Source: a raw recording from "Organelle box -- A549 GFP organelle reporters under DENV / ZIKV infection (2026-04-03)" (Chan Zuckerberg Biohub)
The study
Live human lung adenocarcinoma A549 cells, each well carrying one GFP-tagged organelle marker, were imaged in 3D on a spinning-disk confocal in two uninfected wells, a Dengue virus well and a Zika virus well. The collection lets organelles and cell shape be compared between infected and uninfected cells over time.

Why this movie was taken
It is one uninfected control field (well A2) of the NCLN set, which has 16 control, 9 Dengue and 9 Zika fields. Left panel: GFP-tagged NCLN, an endoplasmic reticulum marker, as a maximum projection that may not span the whole cell depth, shown with gamma 0.7; the brightest parts can saturate. Right panel: label-free phase of the same field, one plane, reconstructed from brightfield. There is no infection, nucleus or membrane channel. Scale 0.352 µm per pixel. Only 4 frames, at 0, 6, 12 and 18 h after the first frame, so cells can move, divide or detach unseen between frames. Contrast is fixed across the set; bleaching, drift and focus are not corrected. Fields of one well may overlap. The field was not chosen for what it shows and may be uneventful.

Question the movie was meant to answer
Without virus, do the NCLN-GFP signal and the shape, number and arrangement of the cells change over 18 h, and if so how?

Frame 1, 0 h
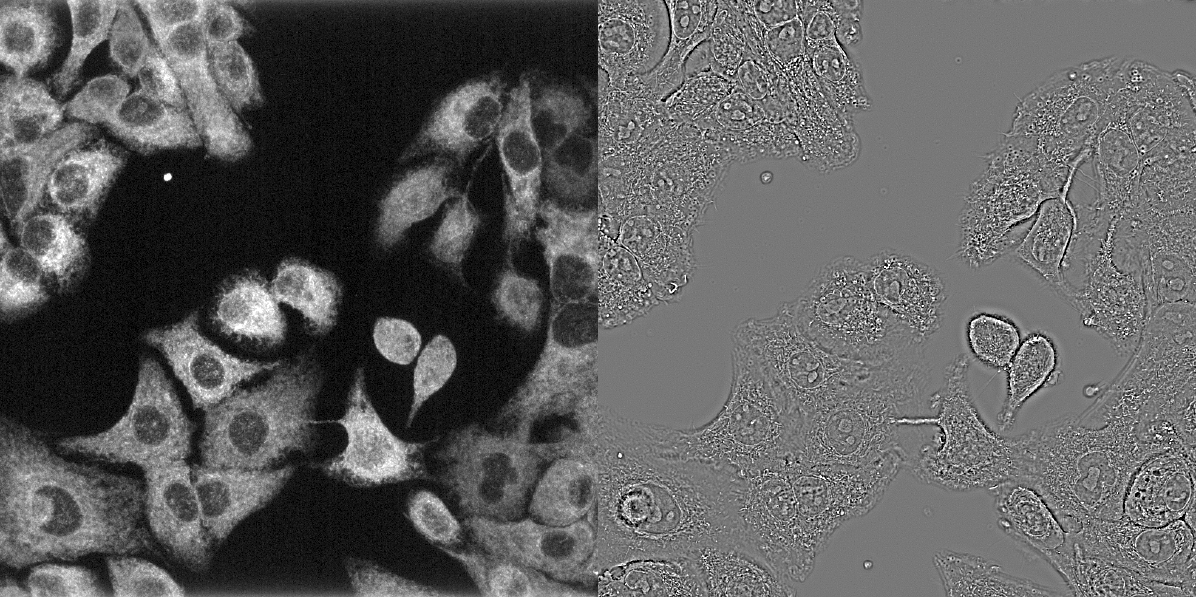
These A549 cells are epithelial-derived tumour cells that crawl, divide and spread into islands, and their endoplasmic reticulum (ER) runs from the nuclear envelope out toward the cell edge. Nicalin (NCLN) is an ER membrane protein; other work places it with TMEM147 and NOMO in a complex that helps the translocon insert multi-spanning membrane proteins. Dengue and Zika viruses remodel ER membranes to replicate, so this uninfected field shows how much the ER and cell shape vary without virus.

The culture is subconfluent: cohesive islands face open substrate into which they could migrate or grow. NCLN-GFP fills the cytoplasm, leaves most nuclei dark and is densest around them. At the island edges it fades before the thin lamellae seen in phase, as expected where ER is sparse. Two neighbouring cells at an island margin are much brighter than most, probably from higher expression or thicker, ER-rich cell bodies.

In the gap, two compact cells, one with a tapered tail, are poorly spread; they could be recent daughters or weakly attached cells. A triangular cell holds a thin process toward the adjacent island. One large cell has a crescent-shaped nucleus beside a round body, possibly a vacuole or an engulfed cell. Such irregular cells therefore occur without infection.

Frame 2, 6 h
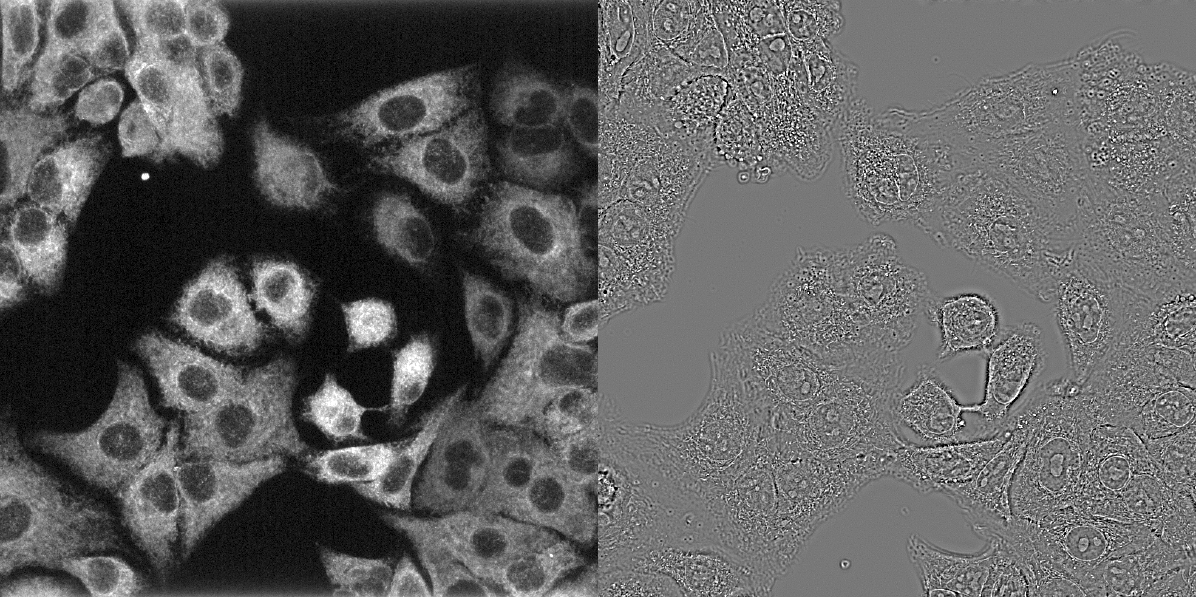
The islands are closing the gap by migrating and spreading as a cohesive sheet. Cells from the right-hand island have advanced toward the upper-left one, and the foremost, probably one of its former edge cells, moved about 37 µm after allowing for field drift, roughly 6 µm per hour. NCLN-GFP makes these cells look separate, but phase shows ER-poor lamellae joining them, so contacts are probably kept as they crawl. Phase also shows two abutting nuclei inside the foremost cell, which its ER signal hides, so it is probably binucleate already.

The triangular cell has probably divided. A compact angular cell and an elongated one now hold its place, and together carry about the same total NCLN-GFP as it did. The oval cell nearby has left its spot and probably became the second elongated cell; the two elongated cells help bridge the lower islands.

The bright marginal pair has flattened: their nuclei are now dark and ringed by ER, and their NCLN-GFP area grew by about a third while total signal rose only about 14%. Thickness therefore explains part of their earlier brightness, but they still outshine flat neighbours, so higher expression probably adds to it.

The two compact cells have grown angular and remain poorly spread. Each carries over a third more NCLN-GFP, which would suit young cells making new ER, or thick cells now better captured by the projection.

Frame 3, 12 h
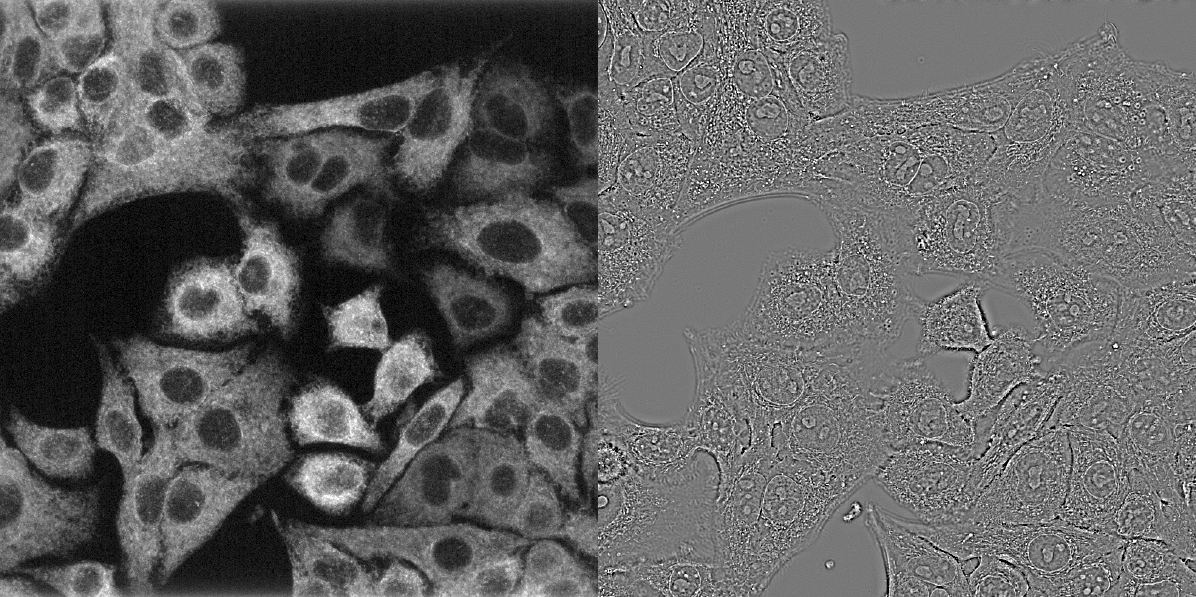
The A549 islands have joined across the upper gap, turning the open channel into a smaller space with a smooth, concave upper edge. Such an edge suggests tension along the joined margin, perhaps from actomyosin, which is not labelled; in other epithelia concave edges close by purse-string contraction, convex ones by lamellipodial crawling (PMC12527913). A right-hand edge cell has stretched its ER-filled cytoplasm toward the upper-left island, whose front cell has spread too, and phase shows continuous lamellae between them. One of the bright pair has elongated upward to meet this bridge.

Beneath the bridge, the former foremost cell has flattened, so NCLN-GFP now shows its two nuclei with a thin ER line between them. The nuclei already abutted at 6 h and have not moved apart, which favours one binucleate cell over two fresh daughters.

At the left edge of the lower-left island, one broad cell is replaced by two small ones whose nuclei together match the area of the earlier single nucleus, so it has probably divided unseen. In the upper-left front, several nuclei lie in NCLN-GFP without clear boundaries between them, either a multinucleate cell or tightly overlapping neighbours.

The lower compact cells have spread, and their nuclei show better, so they were viable and adherent; the uppermost is still thick and angular. NCLN-GFP remains perinuclear and cytoplasmic without a shared rearrangement, and the bright pair still outshines equally flat neighbours, as expected if expression differs.

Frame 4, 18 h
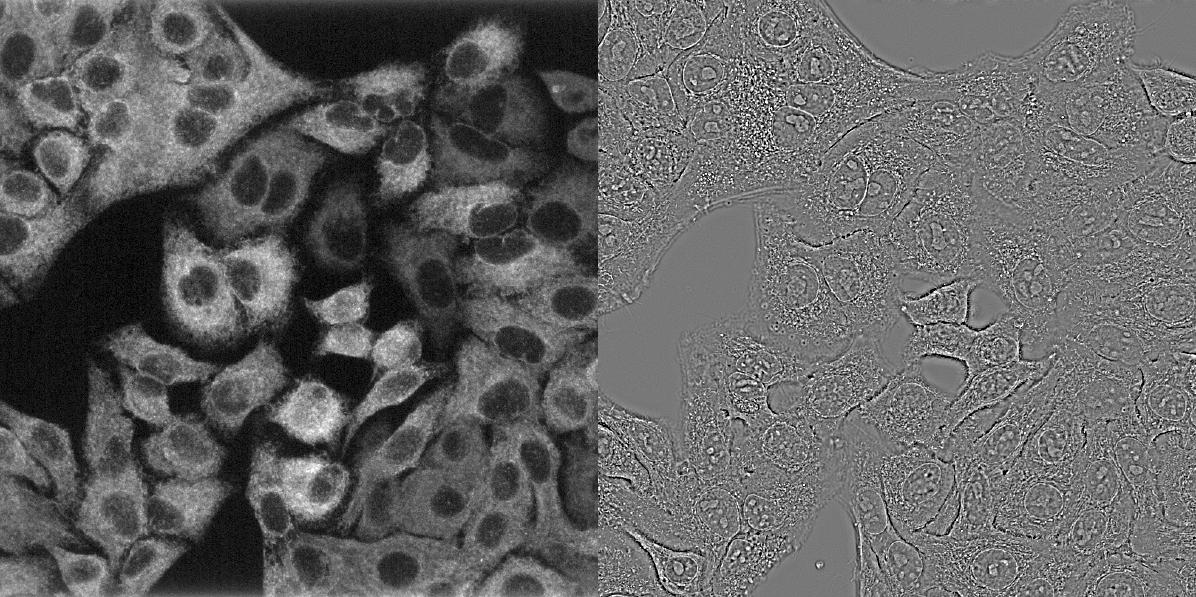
The culture is growing as well as spreading: several cells have probably divided. Two broad A549 cells at the top of the lower-left island are replaced by about four smaller ones, each with its own NCLN-GFP-filled cytoplasm. The uppermost compact cell is replaced by two touching cells, each about two-thirds its area and carrying half its NCLN-GFP, as expected if ER is shared between daughters. The compact cell beside it is probably replaced by two as well, again sharing its signal about equally, and a large right-hand cell by two whose nuclei abut, with ER on opposite sides. No mitosis was caught, so local rearrangement could contribute.

The long bridging cell has lost its ER-filled extension. Where it and one neighbour stood lie a cell with an indented nucleus, one whose nucleus is split into about three ER-rimmed lobes, and one with a rounder nucleus, perhaps after divisions with faulty chromosome segregation. An upper-left cell, in which several nuclei surround a granule-rich centre without visible boundaries, now extends toward them, and phase shows the bridge intact. The paired nuclei below still share one cytoplasm, strengthening the binucleate reading.

The sheet has narrowed the left gap. NCLN-GFP stays perinuclear and cytoplasmic, and the bright pair stays bright although spread, favouring expression differences. Without virus, cell shape, number and arrangement therefore changed more than ER distribution.

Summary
Uninfected A549 cells keep a nucleus-centred ER while the epithelial sheet around it spreads, joins and probably proliferates. At 0 h, cohesive islands face open substrate; NCLN-GFP is dense around dark nuclei and fades before the thin lamellae seen in phase. By 6 h, right-hand edge cells have advanced toward the upper-left island, the foremost by about 37 µm, joined by ER-poor lamellae, so they probably crawl without losing contact. By 12 h, the islands have met and left a smooth concave margin, which suggests tension along a shared edge. The poorly spread cells in the gap, adherent and viable, have become broader or more angular.

Growth adds to this filling in every interval, although no mitosis was caught: one cell in the gap probably divides before 6 h, one at the left margin before 12 h, and several by 18 h, when the gaps have narrowed but not closed. Through all of this, the ER reshapes with each cell, and no field-wide ER rearrangement appears.

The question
Partly answered. Without virus, cell shape and arrangement change strongly: cells cover about two-thirds of the drift-matched field at 0 h and 77%, 84% and 87% at the later times. Cell number rises: nuclei counted by eye in the same patch go from about 38 to about 59, though hidden nuclei, multinucleate cells and cells crossing the field edge make this approximate. NCLN-GFP stays perinuclear and cytoplasmic in all four frames. The bright pair spreads over about two-thirds more area by 18 h while its total signal changes little, so its dimming is mostly flattening. Mean signal over the cell-covered area falls about 14%, against a 13% fall and a 2% rise in two other control fields, so there is no consistent large change. Absolute NCLN level is not resolved, because bleaching, cell thickness, saturation and partial-depth projection all affect brightness. One field cannot represent all controls, and six-hour gaps hide the events themselves.

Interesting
1. The two touching compact cells at 0 h may be sisters. Each gains NCLN-GFP by 12 h, about 1.4- and 1.8-fold, and by 18 h each seems replaced by two cells sharing that signal about equally. Building up ER and then halving it would fit one cell cycle run in parallel from a shared division. Confidence is moderate for the later divisions, low for sisterhood, since thick cells may be incompletely projected; ten-minute, full-depth imaging with a nuclear marker would test it.

2. The gap's concave upper edge at 12 and 18 h carries fine parallel lines in phase, possibly a multicellular actomyosin cable or folded lamella. NCLN-GFP reaches within about 3-4 µm of it, against about 7 µm at the advancing right-hand front at 0 and 6 h. In other epithelia ER forms sheets at concave edges and tubules at convex ones (PMC12527913); this image cannot resolve either, and other edges here also have narrow ER-poor rims. Confidence is moderate for a tensed edge, low for actomyosin or an ER response. Live actin labelling, laser cutting, myosin inhibition and high-resolution ER imaging would distinguish these.

3. Paired nuclei share one cytoplasm from 6 h to 18 h, a nearby nucleus is multilobed at 18 h, and several upper-left nuclei show no boundary between them at 12 and 18 h. Paired nuclei also appear in two other control fields, so they need not indicate infection. Failed cytokinesis, faulty segregation or fusion could explain them. Confidence is moderate for binucleation, low for the multinucleate cell and for cause. DNA and membrane labels with lineage tracking would test it.

